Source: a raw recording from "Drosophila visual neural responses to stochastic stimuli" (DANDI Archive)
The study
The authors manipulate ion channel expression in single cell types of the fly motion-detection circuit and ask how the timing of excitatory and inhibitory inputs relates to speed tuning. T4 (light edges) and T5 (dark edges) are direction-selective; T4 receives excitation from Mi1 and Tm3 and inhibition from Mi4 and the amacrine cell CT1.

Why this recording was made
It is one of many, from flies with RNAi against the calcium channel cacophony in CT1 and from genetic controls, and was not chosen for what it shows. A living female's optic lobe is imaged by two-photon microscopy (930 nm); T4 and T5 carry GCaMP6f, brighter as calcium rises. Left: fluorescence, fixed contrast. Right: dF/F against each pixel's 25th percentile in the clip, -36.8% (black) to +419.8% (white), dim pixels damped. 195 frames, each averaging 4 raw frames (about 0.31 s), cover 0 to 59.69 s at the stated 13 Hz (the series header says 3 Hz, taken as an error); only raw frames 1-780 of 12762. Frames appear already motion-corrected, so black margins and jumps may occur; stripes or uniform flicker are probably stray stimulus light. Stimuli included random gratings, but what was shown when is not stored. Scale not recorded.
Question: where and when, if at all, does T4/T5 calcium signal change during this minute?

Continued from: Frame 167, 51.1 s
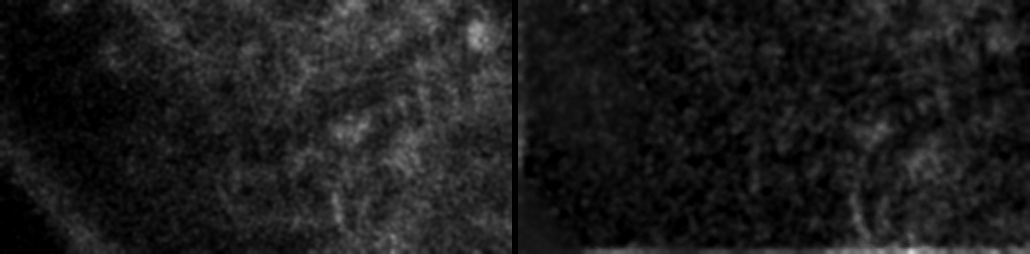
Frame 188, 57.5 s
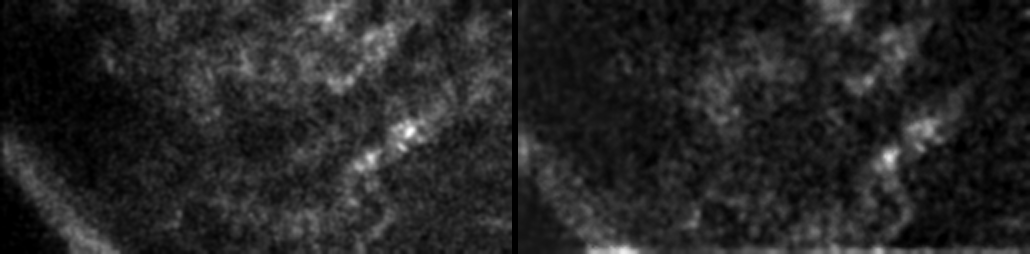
T4/T5 neurons come out of a brief rest with repeated calcium rises in one group of arbors, then activity passes to several groups farther toward the right edge. The population is almost quiet at 52.3 s. A curved patch of upper arbors nearer the lower-left strip lights up by 53.2 s, dims at 54.2 s, partly recovers by 55.4 s and is strongest at 56.6 s. The dip and recovery are smooth, each taking over a second, and the tissue stays in place, so calcium entry probably waned and returned rather than the focus. The patch sits where the sustained response of 28.6-31.4 s was. A thin process and a faint lower cluster join its peak; the process may be a neurite leading from active cells. The lower-left strip brightens in step.

By 57.5 s the patch is only haze, while clumps along the inner right-hand band, a beaded band above it and a site at the upper margin are active. The innermost clumps lead at 57.2 s, with nothing travelling through the space between, so excitation probably reached columns viewing other points in space by a separate route, as near 33 s.

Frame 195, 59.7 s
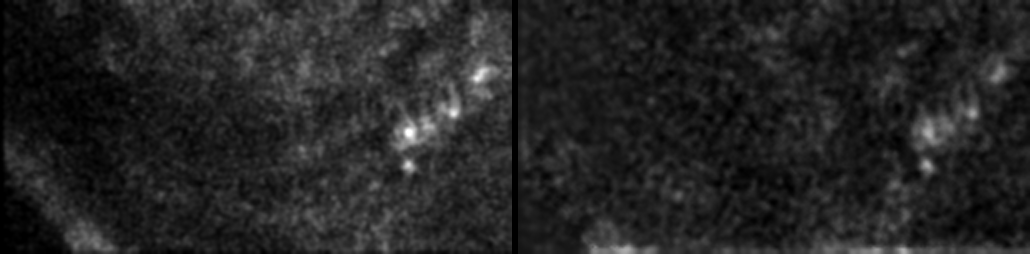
T4/T5 activity ends the minute with another outward sweep along the right-hand band, the direction seen near 11 s and opposite to that near 33 s. The inner clumps lead, the middle ones are strongest at 58.5 s, and by 59.4 s the outer arbors and a site near the right edge have joined while the inner end is fading. In the upper neuropil, activity that was only haze at 57.5 s revives nearer the right edge and is compact and brightest at 58.8 s, so excitation probably crossed successive columns in both places.

The whole sequence closely follows that of 8.6-11 s: the upper cluster, the V-shaped patch, the band, the curved process and the spot below it come on in nearly the same places and order, about 49 s later. The same input has probably returned, and the same cells have probably answered it. If these are also the arbors that swept the other way near 33 s, responses in both directions favour a layer of intermixed T4 or T5 subtypes.

The curved process joining the inner clumps strengthens and fades with them, so it is probably a neurite of those cells.

By 59.7 s the band and this spot remain clearly active, with the middle clumps brightest and the outer end weaker.

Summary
T4 and T5 compute motion direction by combining excitatory and inhibitory inputs with different timing from neighbouring visual columns; GCaMP6f reports the resulting calcium. This fly is labelled as carrying cacophony RNAi in CT1. The population began near rest, with isolated changes until about 7.7 s. Calcium then rose in several arbor groups at 8.0-8.9 s. Activity moved outward along the right-hand band near 10-13 s, and through two facing groups, toward the middle of the neuropil, at 11.1-12.9 s. It subsided by 17.5 s.

A weaker bout followed, with a lower sweep toward the middle at 23.4-24.9 s and a sustained upper patch at 28.6-31.4 s. A second broad response at 33.2 s moved the other way: inward along the band by 33.8 s, and toward the lower-left strip at 34.2-35.1 s. At 45.5-47.4 s activity again crossed the neuropil toward the strip. At 57.5-59.7 s the outward sequence of 8.6-11 s returned in nearly the same places and order. Visual drive probably crossed successive columns: five other flies of the dataset, two of them controls, were also almost silent before 8 s and active at 8.3-15 and 33-36 s, as a shared stimulus schedule would produce.

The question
Largely answered for where and when. T4/T5 calcium changed repeatedly and locally, mainly in the right-hand band, the lower middle arbors and several upper patches. The strongest coordinated periods were 8.6-15 s, 33.2-35.4 s and 57.5-59.7 s, with weaker bouts at 22-32 and 45.5-48 s. The lower-left strip probably also responded (8-9, 11.7-12.3, 32.9-36 and 56.5-58 s), because it brightened far more than its small displacements explain; its thin rim near 13.5 s, the lower margin line and some thin processes are less secure. The movie cannot identify T4 versus T5, layer or stimulus, and one fly cannot show how CT1 cacophony affects tuning.

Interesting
1. The 57.5-59.7 s sequence repeats that of 8.6-11 s after about 49 s, clump by clump (mean spatial correlation 0.67, the best match in the minute). A repeating stimulus driving the same cells would explain it. Confidence is high for the repeat, moderate for the cause. The stored stimulus times, or the rest of the recording, would test it.

2. Activity travels outward or toward the middle near 9-13, 23-25 and 57.5-59.4 s, but the other way near 33-35 and 46-47 s; the strip's outer end responds early in the 12 s sweep and late in the 35 s one. Opposite motion read by intermixed dendrites could explain this; so could separate inputs arriving in sequence. Confidence is moderate to high for the order, low for the mechanism. Receptive-field mapping with edges of both polarities and directions, using T4- or T5-specific drivers, would separate these.

3. The upper patch near the strip stays active from 28.6 to 31.4 s and again, unevenly, from 52.6 to 56.6 s, when most of the other flies are almost silent. It may reflect columns that only this field of view includes, local differences in drive or inhibition, or spontaneous activity. Confidence is high for persistence, low for cause. Brief local flashes, volumetric imaging with a calcium-insensitive reference, and CT1 knockdown compared with controls would test these.

